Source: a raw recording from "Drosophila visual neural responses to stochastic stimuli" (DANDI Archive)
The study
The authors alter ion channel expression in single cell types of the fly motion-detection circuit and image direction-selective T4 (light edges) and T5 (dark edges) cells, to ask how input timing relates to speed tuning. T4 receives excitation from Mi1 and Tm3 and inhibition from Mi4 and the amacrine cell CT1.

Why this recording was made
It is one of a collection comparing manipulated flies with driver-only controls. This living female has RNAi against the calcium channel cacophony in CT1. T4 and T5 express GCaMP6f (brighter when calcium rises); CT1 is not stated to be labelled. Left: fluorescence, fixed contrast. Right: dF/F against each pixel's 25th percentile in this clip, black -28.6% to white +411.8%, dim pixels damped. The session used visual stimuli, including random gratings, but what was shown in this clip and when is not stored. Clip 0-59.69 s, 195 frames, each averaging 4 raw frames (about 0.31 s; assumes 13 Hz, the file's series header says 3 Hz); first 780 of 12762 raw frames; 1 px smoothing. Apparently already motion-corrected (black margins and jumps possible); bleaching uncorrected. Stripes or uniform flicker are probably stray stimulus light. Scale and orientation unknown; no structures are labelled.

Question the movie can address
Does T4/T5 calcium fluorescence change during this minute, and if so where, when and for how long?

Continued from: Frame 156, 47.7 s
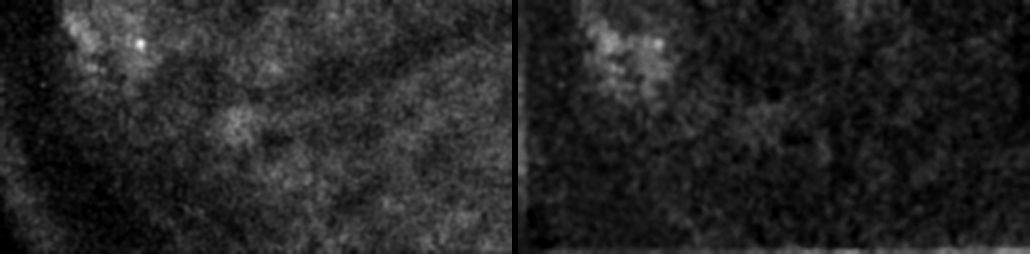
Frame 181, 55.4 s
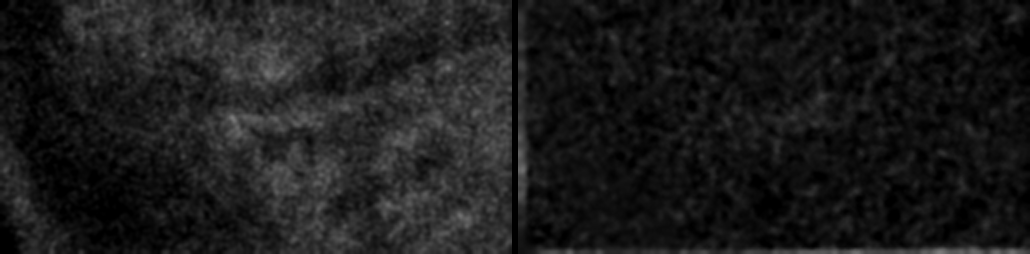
T4/T5 activity fades at the dark tissue edge, and a second, weaker response follows at other sites. While the two-lobed group was still decaying, a compact patch on the row, the site of the 46.8 s cluster, began to rise again at 48.0 s; it reaches about 115% above baseline by 48.9 s and stays raised until 50.5 s. At 49.5-50.5 s a second bright profile appears far away along the dim band, at the edge of the field, with weaker rises in the lower neuropil. Only a weak trace along the strand remains at 51.7 s, and from 52.9 to 55.4 s the population is quiet.

The field's overall fluorescence dips at 48.6 s and peaks again at 49.5 s, so two responses close together explain the roughly six seconds of activity better than one long one. The second does not travel as an orderly front, so it may be a different stimulus, or motion in a direction that these layers prefer less.

The tissue shifts by up to two pixels around 48.6-49.2 s and its texture changes slightly, so an angled neurite prominent then may partly have come into focus. The length of activity does not implicate CT1.

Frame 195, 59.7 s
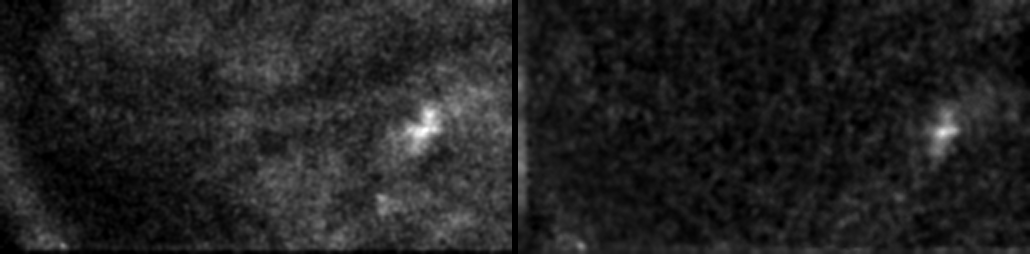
T4/T5 cells begin a fifth response just before the clip ends, and it replays the opening of the first, about 48.6 s later. The wedge across the dark gap rises first, from 56.9 s to nearly 80% above baseline at 57.5 s, with weaker rises in the lower neuropil. A patch beyond the dim band peaks at 58.8 s. A compact, zigzag cluster on the oblique strand then lights up by 59.1 s and is strongest at 59.4-59.7 s, in both raw fluorescence and dF/F.

Wedge, patch and strand led in that order from 8.6 to 11.1 s as well, and at the same places. A stimulus sequence that repeats after about 49 s best explains this. All but one of the other recordings, the most motion-disturbed, show the same repeat, controls included, so it is not a product of this fly's movement.

The cluster stays in nearly the same place as it brightens, which favours calcium entry, and the wedge's border does not move. Slight blurring of the dim band and strands at 59.7 s still suggests a little refocusing. The clip ends before any travelling sweep follows, so this response's full course and CT1's effect remain unknown.

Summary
T4 and T5 detect motion by comparing excitation and inhibition from neighbouring points of the eye. Other work shows that CT1 inhibits both types column by column; cacophony knockdown should weaken its GABA release.

Here T4/T5 calcium stayed low between brief responses (about 3-8, 39-45 and 53-56.5 s). Four times a front of activity crossed retinotopic processes in about 2 s: inward from the dark tissue edge at 11.4-13.2 and 23.4-25.2 s, and the opposite way at 33.5-35.4 and 45.5-47.7 s. The inward fronts were strongest in a lower layer, the outward ones in the adjacent row along the dim band. That fits neighbouring layers with opposite preferred directions, as in lobula plate layers 1 and 2 [PMC5582866]; this identity is a guess. Weaker activity preceded or followed most sweeps, and a fifth response from 56.9 s replayed the opening of the first (8.3-11.1 s).

Flies in other recordings, driver-only controls included, responded at much the same times, so a shared stimulus sequence is the likely cause. No sustained activity appeared that weakened inhibition might explain.

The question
Yes. T4/T5 fluorescence changes, locally and briefly, against a quiet population. In the sweeps each site rises and falls within roughly a second, by up to about 380% above baseline. Strong signals lie in the lower layer and the row, with weaker ones beyond the dim band, on the oblique strand (9.8-13.8, 22.5-24.9, 34.8-38.5, from 59 s) and in the wedge across the dark gap (8.3-9.8, 12.0-13.2, 33.0-35.4, 57-58.8 s).

Calcium entry explains most of this: inactive neuropil kept its texture, shifts were usually a pixel or less, and the wedge brightened without its border moving. Focus is least certain around 47-50 s, when the tissue shifted by up to two pixels, and for puncta at the border near 27.4 s. Without stimulus records and a matched comparison, the clip cannot show speed tuning or CT1's effect.

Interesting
1. Opposite sweeps use different layers: the lower layer reached on average about 310% and 163% in the inward sweeps against 114% and 70% outward, and the row about 92% and 55% against 302% and 187%. Direction selectivity therefore appears present despite the knockdown; whether it is weakened is unknown. Confidence: high for the reversal and layer switch, moderate for lobula plate layers. Test: align to stimulus direction, label the layers, and compare many flies with controls.

2. The response pattern repeats after about 48.6 s, in this fly and in four of five others. A looping stimulus sequence is the simplest cause. Confidence: high for the repeat, fairly high for the stimulus. Test: align to stimulus logs, and record in darkness.

3. The wedge, the strand and the patch beyond the dim band respond at their own times, the patch to both sweep directions. They may be other arbor fields, such as dendrites, or cells with other preferred directions. Confidence: low. Test: image volumetrically with medulla and lobula complex labelled, mapping receptive fields with small local stimuli.

